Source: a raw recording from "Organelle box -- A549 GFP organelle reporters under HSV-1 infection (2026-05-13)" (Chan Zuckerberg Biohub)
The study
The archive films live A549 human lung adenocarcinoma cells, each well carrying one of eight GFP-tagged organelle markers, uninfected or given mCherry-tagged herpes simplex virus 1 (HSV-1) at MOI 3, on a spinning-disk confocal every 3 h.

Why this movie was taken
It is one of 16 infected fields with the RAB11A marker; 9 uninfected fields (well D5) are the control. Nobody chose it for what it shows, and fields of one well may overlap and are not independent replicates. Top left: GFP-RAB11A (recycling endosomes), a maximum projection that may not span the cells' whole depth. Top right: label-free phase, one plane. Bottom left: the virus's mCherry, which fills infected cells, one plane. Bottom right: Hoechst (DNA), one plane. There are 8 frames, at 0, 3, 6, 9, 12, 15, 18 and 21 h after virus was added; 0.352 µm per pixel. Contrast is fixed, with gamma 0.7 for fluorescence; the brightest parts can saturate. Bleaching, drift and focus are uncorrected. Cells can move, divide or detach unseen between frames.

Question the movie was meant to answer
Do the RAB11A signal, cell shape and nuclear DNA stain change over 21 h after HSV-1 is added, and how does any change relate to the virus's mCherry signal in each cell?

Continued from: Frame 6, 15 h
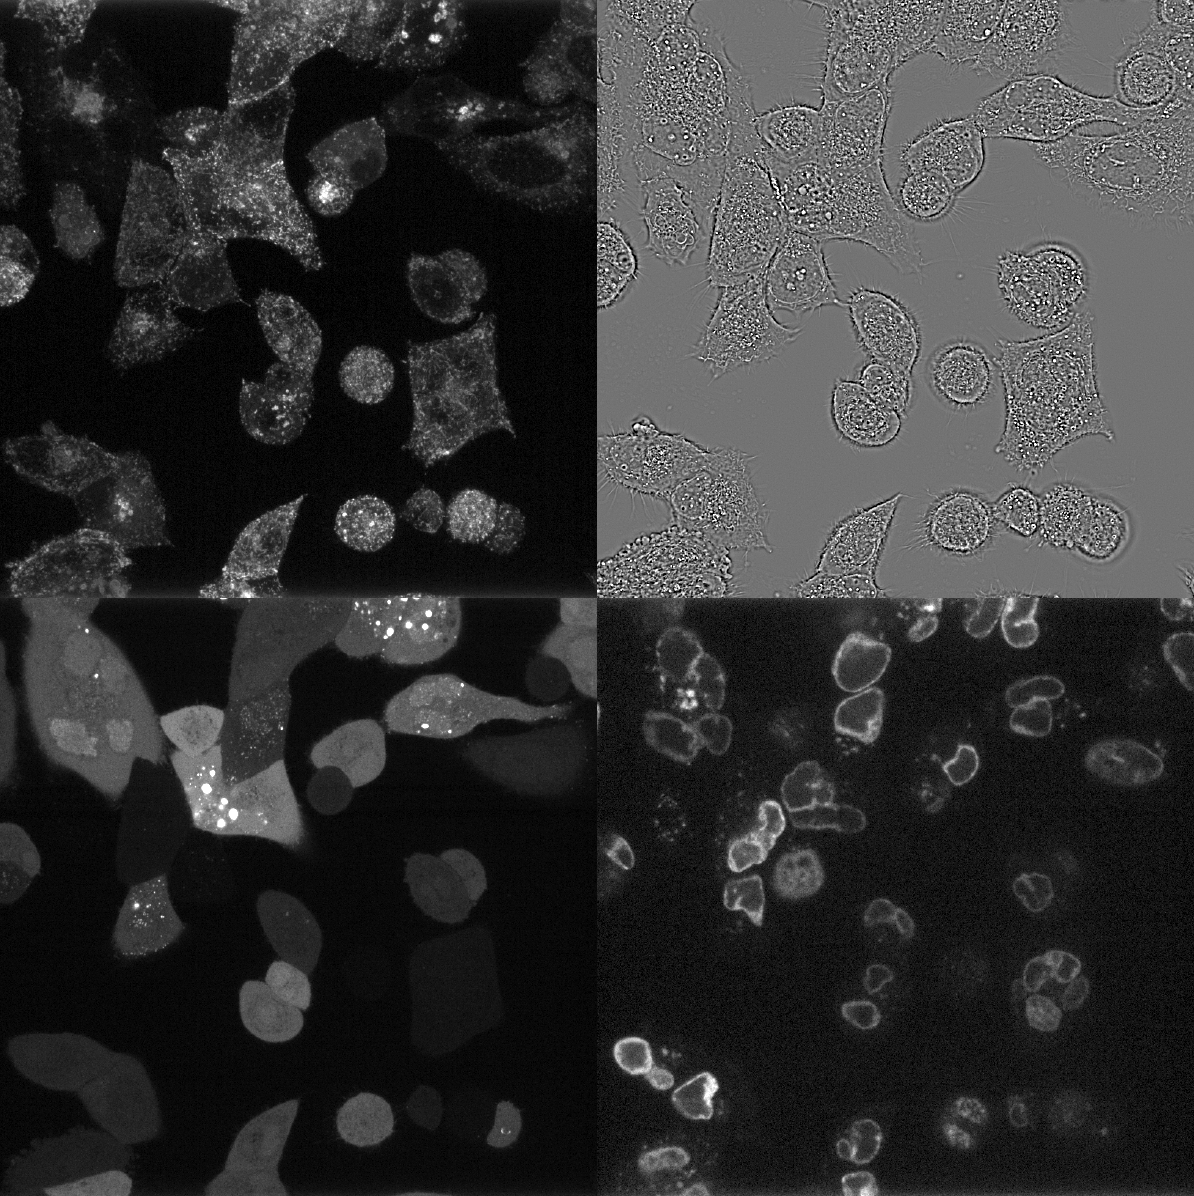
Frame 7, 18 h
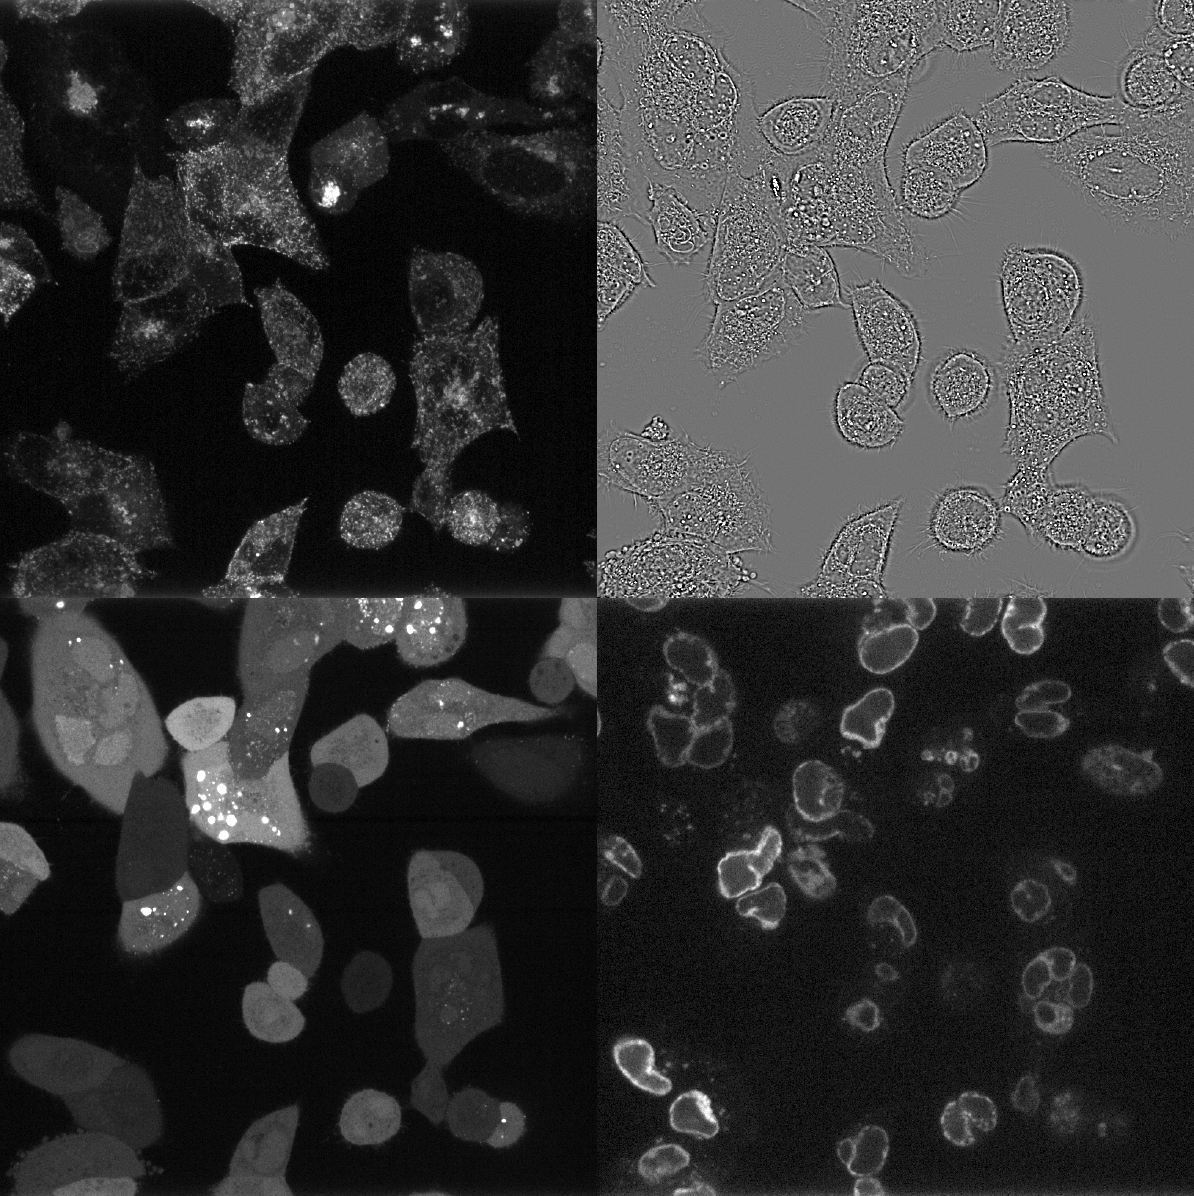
The late-positive cells are catching up, so viral protein output is still rising although expression started at very different times. The spread multinucleate cell has gone from faint to clear mCherry, with speckles around its nuclei. The barely positive central-group cell remains dim, yet its mottled chromatin has coarsened around larger dark areas, supporting chromatin reorganisation ahead of strong mCherry. The central cell's foci are still multiplying. The mCherry step between the speckled central-group cell and the cell above it has vanished, but a RAB11A border still separates them, so catch-up expression explains this better than fusion.

RAB11A has gathered into compact juxtanuclear clusters in several cells: among the nuclei of the upper-left mass and the multinucleate cell, and in the small, strongly mCherry-positive oval cell of the central group. The most intense cluster remains in the round cell beside that group, whose mCherry is much weaker. Centrosomal collection of recycling membrane probably explains this. It is not uniform, since the island pair's coarse patches have faded while its mCherry stays high.

One cell right of the central group has exchanged a single rimmed nucleus for several small DNA bodies, suggesting nuclear fragmentation, although a lobed nucleus cut by one plane could look similar. It retains mCherry, so it has not visibly lysed.

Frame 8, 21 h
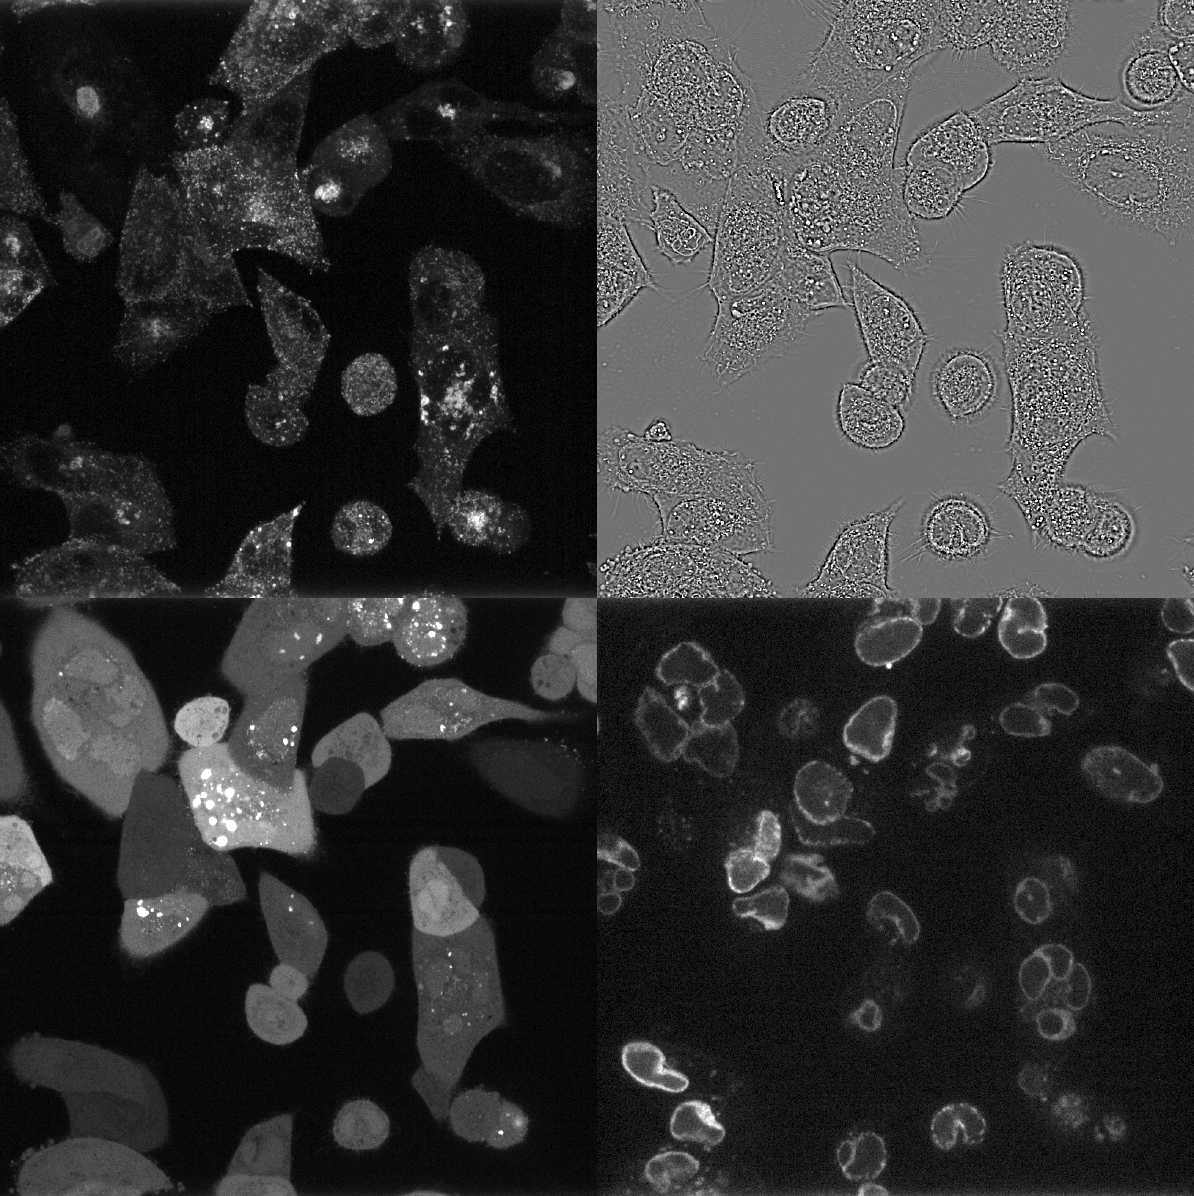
By 21 h the infected cells are still holding viral protein rather than lysing in numbers: nearly every cell keeps its mCherry, and the cell capping the multinucleate cell has brightened. Two sharp mCherry steps have softened, between the barely positive central-group cell and its neighbour, and in the pair at lower right. Both central cells brightened, the dimmer one more, so catch-up expression is enough to explain that step. Fusion with mixing cytoplasm or overlap could also do this, and equal mCherry alone does not show it.

RAB11A has coarsened most in the multinucleate cell, into a dense central cluster with bright outlying patches as its mCherry foci multiply. The lower-right pair's cluster brightens too, while the upper-left mass's becomes smaller. Recycling membrane is probably being gathered or swollen, but a uniformly mCherry-positive round cell stays finely punctate, so expression alone does not predict it.

The dim cell at right has a clearer DNA rim than at 18 h, consistent with chromatin displacement. Its mCherry has not risen, however, and a partial rim was visible at 12 h but not at 15–18 h, so focus may explain the change. The suspected fragmented nucleus now shows elongated, seemingly connected profiles, making a convoluted nucleus more plausible.

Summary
RAB11A-marked membranes return internalised cargo to the cell surface, while HSV-1 replicates in the nucleus and needs cytoplasmic membranes to envelope its capsids. At 0 h the cells were spread, with RAB11A puncta, juxtanuclear clusters and mostly evenly stained nuclei, though a few were already abnormal. By 6 h the sheet had pulled apart into narrow and round cells, its coverage falling from about 80% to 60% of the field and then to 46% at 12 h, while mCherry was detectable in only about three cells at 6 h. Viral expression spread through most cells by 12 h and nearly all by 15 h, then kept rising to 21 h. From 6 h, first in an island cell and in a still mCherry-negative cell, DNA became a rim around dim interiors; several such interiors later concentrated mCherry, as expected if replication compartments displace host chromatin. From 12 h some cells formed coarse RAB11A patches or compact clusters, most clearly at 18–21 h. Retraction was not final: one multinucleate cell spread again by 15 h. Mass lysis did not occur.

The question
Largely answered at the level of fields. All three features change here and in two other infected fields but not in three uninfected ones, which spread to 95–100% coverage, kept mostly even nuclei and showed no rise in RAB11A clusters. DNA is the most consistent: measured nuclei with a dim interior go from 4% at 0 h to about half at 12 h and three quarters at 21 h, against at most a fifth in any uninfected frame. Shape changes earliest, before most cells show mCherry. RAB11A clusters occupy about 0.5% of cell area early, 1.5% at 12 h and 2.5% at 21 h, although thickness contributes and some positive cells stay punctate. Cell by cell, the link to mCherry is clearest at 12 h: pooling three infected fields (59 nuclei), brighter cells have emptier nuclear interiors (rank correlation −0.53) and more concentrated RAB11A (0.49). Both links disappear by 18–21 h, when nearly all cells are positive. Chromatin can change while mCherry is undetectable or very low, so mCherry is a late mark of infection. Each condition is one well, so a well or inoculum effect is not excluded.

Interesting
1. Extranuclear Hoechst-bright spots lie among the upper-left mass's nuclei from 12 to 21 h, near its RAB11A cluster once that becomes compact at 15 h. They could be nuclear fragments, cytoplasmic DNA or dye trapped in lysosomes; fainter Hoechst puncta beside nuclei already at 3 h make trapped dye plausible. The overlap is moderately convincing, its cause unknown. Confocal stacks with viral-DNA FISH, lamin and LAMP1 would distinguish them.

2. Large mCherry foci multiply in the central cell from 12 to 21 h, while its equally bright oval neighbour stays diffuse. At 12 h nearly all lie within its two nuclei, many coincide with bodies visible in phase, and smaller ones later appear outside. They could be viral protein aggregates or assembly sites. Their nuclear position is clear at 12 h, their identity is not. Capsid staining, correlative electron microscopy and photobleaching could test this.

3. The upper-left mass forms between 6 and 9 h, when the border between two cells that already held at least two nuclei each disappears, and it later gathers one RAB11A cluster, perhaps because fusion pooled their centrosomes. I am moderately confident of fusion. Equal mCherry alone is weak evidence, since one central pair reached the same level while a RAB11A border persisted. Mixing differently labelled cells, faster imaging, centrosome staining and a viral glycoprotein B mutant could test it.

